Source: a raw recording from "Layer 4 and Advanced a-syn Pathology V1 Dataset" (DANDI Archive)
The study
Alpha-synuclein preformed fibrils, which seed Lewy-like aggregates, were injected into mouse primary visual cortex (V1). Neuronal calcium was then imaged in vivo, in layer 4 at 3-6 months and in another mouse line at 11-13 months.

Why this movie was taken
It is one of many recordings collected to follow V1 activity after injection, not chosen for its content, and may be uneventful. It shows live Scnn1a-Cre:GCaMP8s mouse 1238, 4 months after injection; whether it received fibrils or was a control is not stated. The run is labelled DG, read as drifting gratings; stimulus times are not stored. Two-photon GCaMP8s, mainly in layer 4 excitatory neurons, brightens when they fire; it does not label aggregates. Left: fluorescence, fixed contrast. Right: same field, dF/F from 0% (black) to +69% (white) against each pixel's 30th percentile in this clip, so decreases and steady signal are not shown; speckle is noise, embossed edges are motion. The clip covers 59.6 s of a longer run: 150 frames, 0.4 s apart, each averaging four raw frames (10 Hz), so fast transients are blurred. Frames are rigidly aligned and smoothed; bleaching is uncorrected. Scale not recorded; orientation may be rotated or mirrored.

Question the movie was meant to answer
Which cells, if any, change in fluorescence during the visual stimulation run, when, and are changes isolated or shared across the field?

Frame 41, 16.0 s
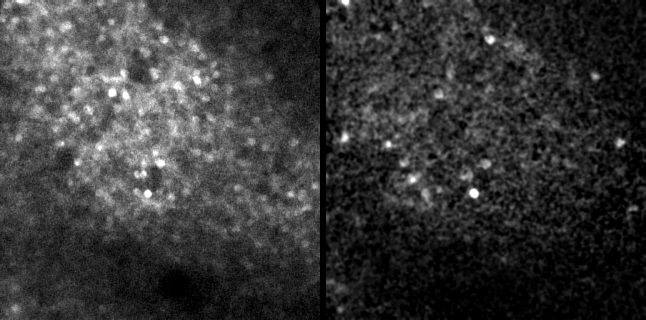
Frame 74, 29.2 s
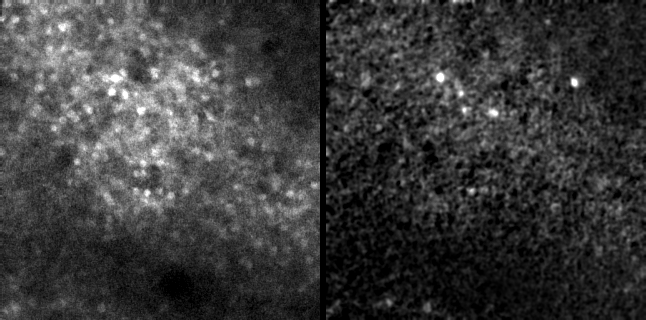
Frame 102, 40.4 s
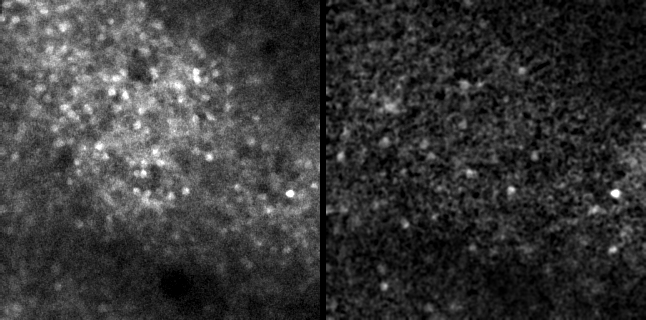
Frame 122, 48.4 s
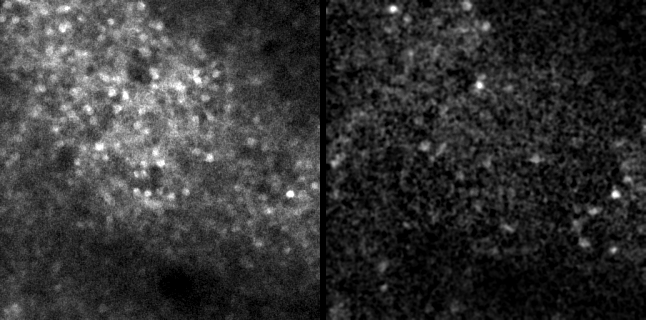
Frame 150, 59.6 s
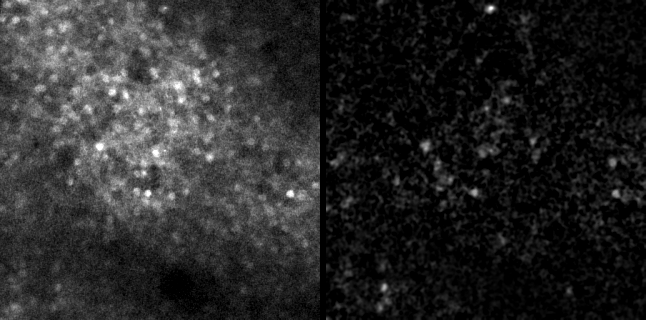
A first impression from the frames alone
One layer 4 neuron switches from near-silence to more than 20 s of repeated, bout-like calcium elevation. Seen: the soma lies at or below its surroundings for most of the first 30 s. It becomes saturated in dF/F and bright in raw fluorescence from about 35.6 to 41.6 s, is weaker near 43-46 s, and is strong again near 48, 52 and 56 s before weakening. No other cell here shows so large and long a change. Known: GCaMP8s decays much faster than this, so one burst that clears slowly is unlikely. Inference: sustained or repeated firing, perhaps to one repeated or preferred grating, in a brain-state change, or from altered excitability. The late bouts fall between field-wide collapses, so part of the modulation may be optical. Treatment is unknown, so this is not evidence of pathology.

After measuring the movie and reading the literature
Visual neuron's high state shared by scattered cells
One nerve cell in a mouse's visual cortex climbed over half a minute to a high, roughly four-second pulsing calcium level, but it was already active before and 14 other cells scattered across the field followed a similar course, so it looks like an extreme member of a small group rather than a lone cell switching on.

What cannot be tested comes first: stimulus times, running, pupil and treatment are not stored, so neither stimulus locking nor the cause of the change can be shown.

The picked cell is real. It has the largest early-to-late change of 312 cells (+0.55 dF/F; next +0.34) and the only run of 20 s or more above threshold (28.4 s), whichever neuropil coefficient is used. Local structure, shifts and neighbours rule out a jump into focus as far as a single plane can. Averaging four frames blurs spikes but cannot create a 28 s rise. The clip and display do shape the story: the 30th-percentile baseline hides the early signal, and clipping of up to 32 of 37 soma pixels makes the flat plateau. The less clipped rim still rises about fourfold. A one-minute excerpt also cannot show whether the high state is rare in this cell.

Two parts of the first reading fail. The cell was not near-silent: transients occur from 7.6 s on, and the level climbs in steps and falls back at 30.8 s. And it is not alone: 14 of 311 other cells share its time course at r above 0.6, where shifted traces give 2 at the 95th percentile, and they are scattered across the field. Its size and duration are unusual, its pattern is not.

The bouts recur about every 4 s (12 onsets, R 0.78). After correcting for scanning periods or shuffling its own intervals, p is 0.005-0.019, so this is moderate evidence. Support comes from the field signal: a 0.25 Hz peak in 3 of 4 other gratings runs and not in the one spontaneous run. Evidence against: in this movie the peak is broad, the target is the only locked cell of 44 tested, and one gratings run has no rhythm. I infer a stimulus cycle of about 4 s, at 70%. Field-wide optical change is not enough, because the rim falls 25-40% in troughs where the ring falls 8-13%.

Runs as long as this appear in 0 of 5 other movies; runs of at least 8 s appear in 10 of 292 cells in the same mouse's other gratings run, 1 of 266 in another mouse, and none in the other three movies.

The nearest paper I opened, PMC7092962, finds about 90% of layer 4 cells responding to gratings. PMC6971207 reports adaptation in this cell class, the opposite direction. What is left is one extreme cell with scattered followers in one clip: most likely ordinary tuning or state variation, with no bearing on fibril pathology.

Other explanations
1. Optical brightness loss makes the bouts. The bouts fall between field dips and the rim correlates with the ring late on (r 0.61). But rim minus ring falls 25-40% in the five late troughs against 8-13% for the ring. Contributes some; sole cause 5%. Light leak: dips scale with local brightness (relative slope 0.96 dim corner, 1.12 bright patch), which argues against it; the vessel test failed because 87% of its pixels are clipped.

2. Focus or lateral motion. Structure stable, neighbours flat. A slow drift might mimic the shared step in other cells, but 11 up against 2 down and abrupt rises argue against it. Axial motion was not measured directly. 4%.

3. One burst clearing slowly. Repeated rises exclude a single burst. Decays in some cells take several seconds ([82,248]), so summation may raise the floor between cycles. Contributor 40%, whole cause 5%.

4. Several effective directions in a row late in the clip. Fits a scattered subset. Untestable without stimulus logs. 35% as main cause of the climb.

5. Running or arousal acting on a subset. Median floor trend over all cells is -0.18, so no field-wide gain step. Untestable without behaviour. 35%.

6. Fibril-related excitability or calcium handling. Treatment unknown; 3%.

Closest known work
Nearest opened: PMC7092962 (passages): two-photon V1 with drifting gratings; about 90% of layer 4 cells respond, preferred response 28.9% dF/F. Same: grating-driven layer 4 cells. Differs: trial averages with a sliding baseline, which removes slow level changes. What is left as new here is only the time course of one cell and 14 followers in one minute.

PMC6971207 (passages): Scnn1a-Cre layer 4 calcium imaging; responses to a familiar phase-reversing grating adapt strongly within a session. The target moves the other way, but the stimulus here is unknown.

PMC8397750 (abstract only): V1 responses are episodic and variable in gain, over weeks and to movies.

PMC8643497 (passages): striatal fibril seeding, layer 2/3 of somatosensory cortex, 9 months; more activity, unaltered kinetics. Differs in area, layer, age, and has treatment groups.

PMC10060165 (passages): jGCaMP8s described as fast rise, slow decay within its family; excerpts read did not give its decay after long responses in mouse V1.

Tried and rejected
My first draft called the climb cell-specific; the correlation test came out against that and the claim is withdrawn. My first p of 0.0002 for the 4 s clock is replaced by 0.005-0.019. Matching the cell to the two other runs of this mouse, with flips and rotations: no match. Vessel light-leak test: uninformative. Raw drop of target against bright cells: 14.8% versus median 8.6%, but the target is clipped, so the rim was used. Core response per cycle was not interpreted because of clipping; rim responses per cycle are uneven, from -10 to +27 counts, and near zero (3 to 5) at 2.8, 14.8 and 18.8 s. Nuclear filling could not be judged.

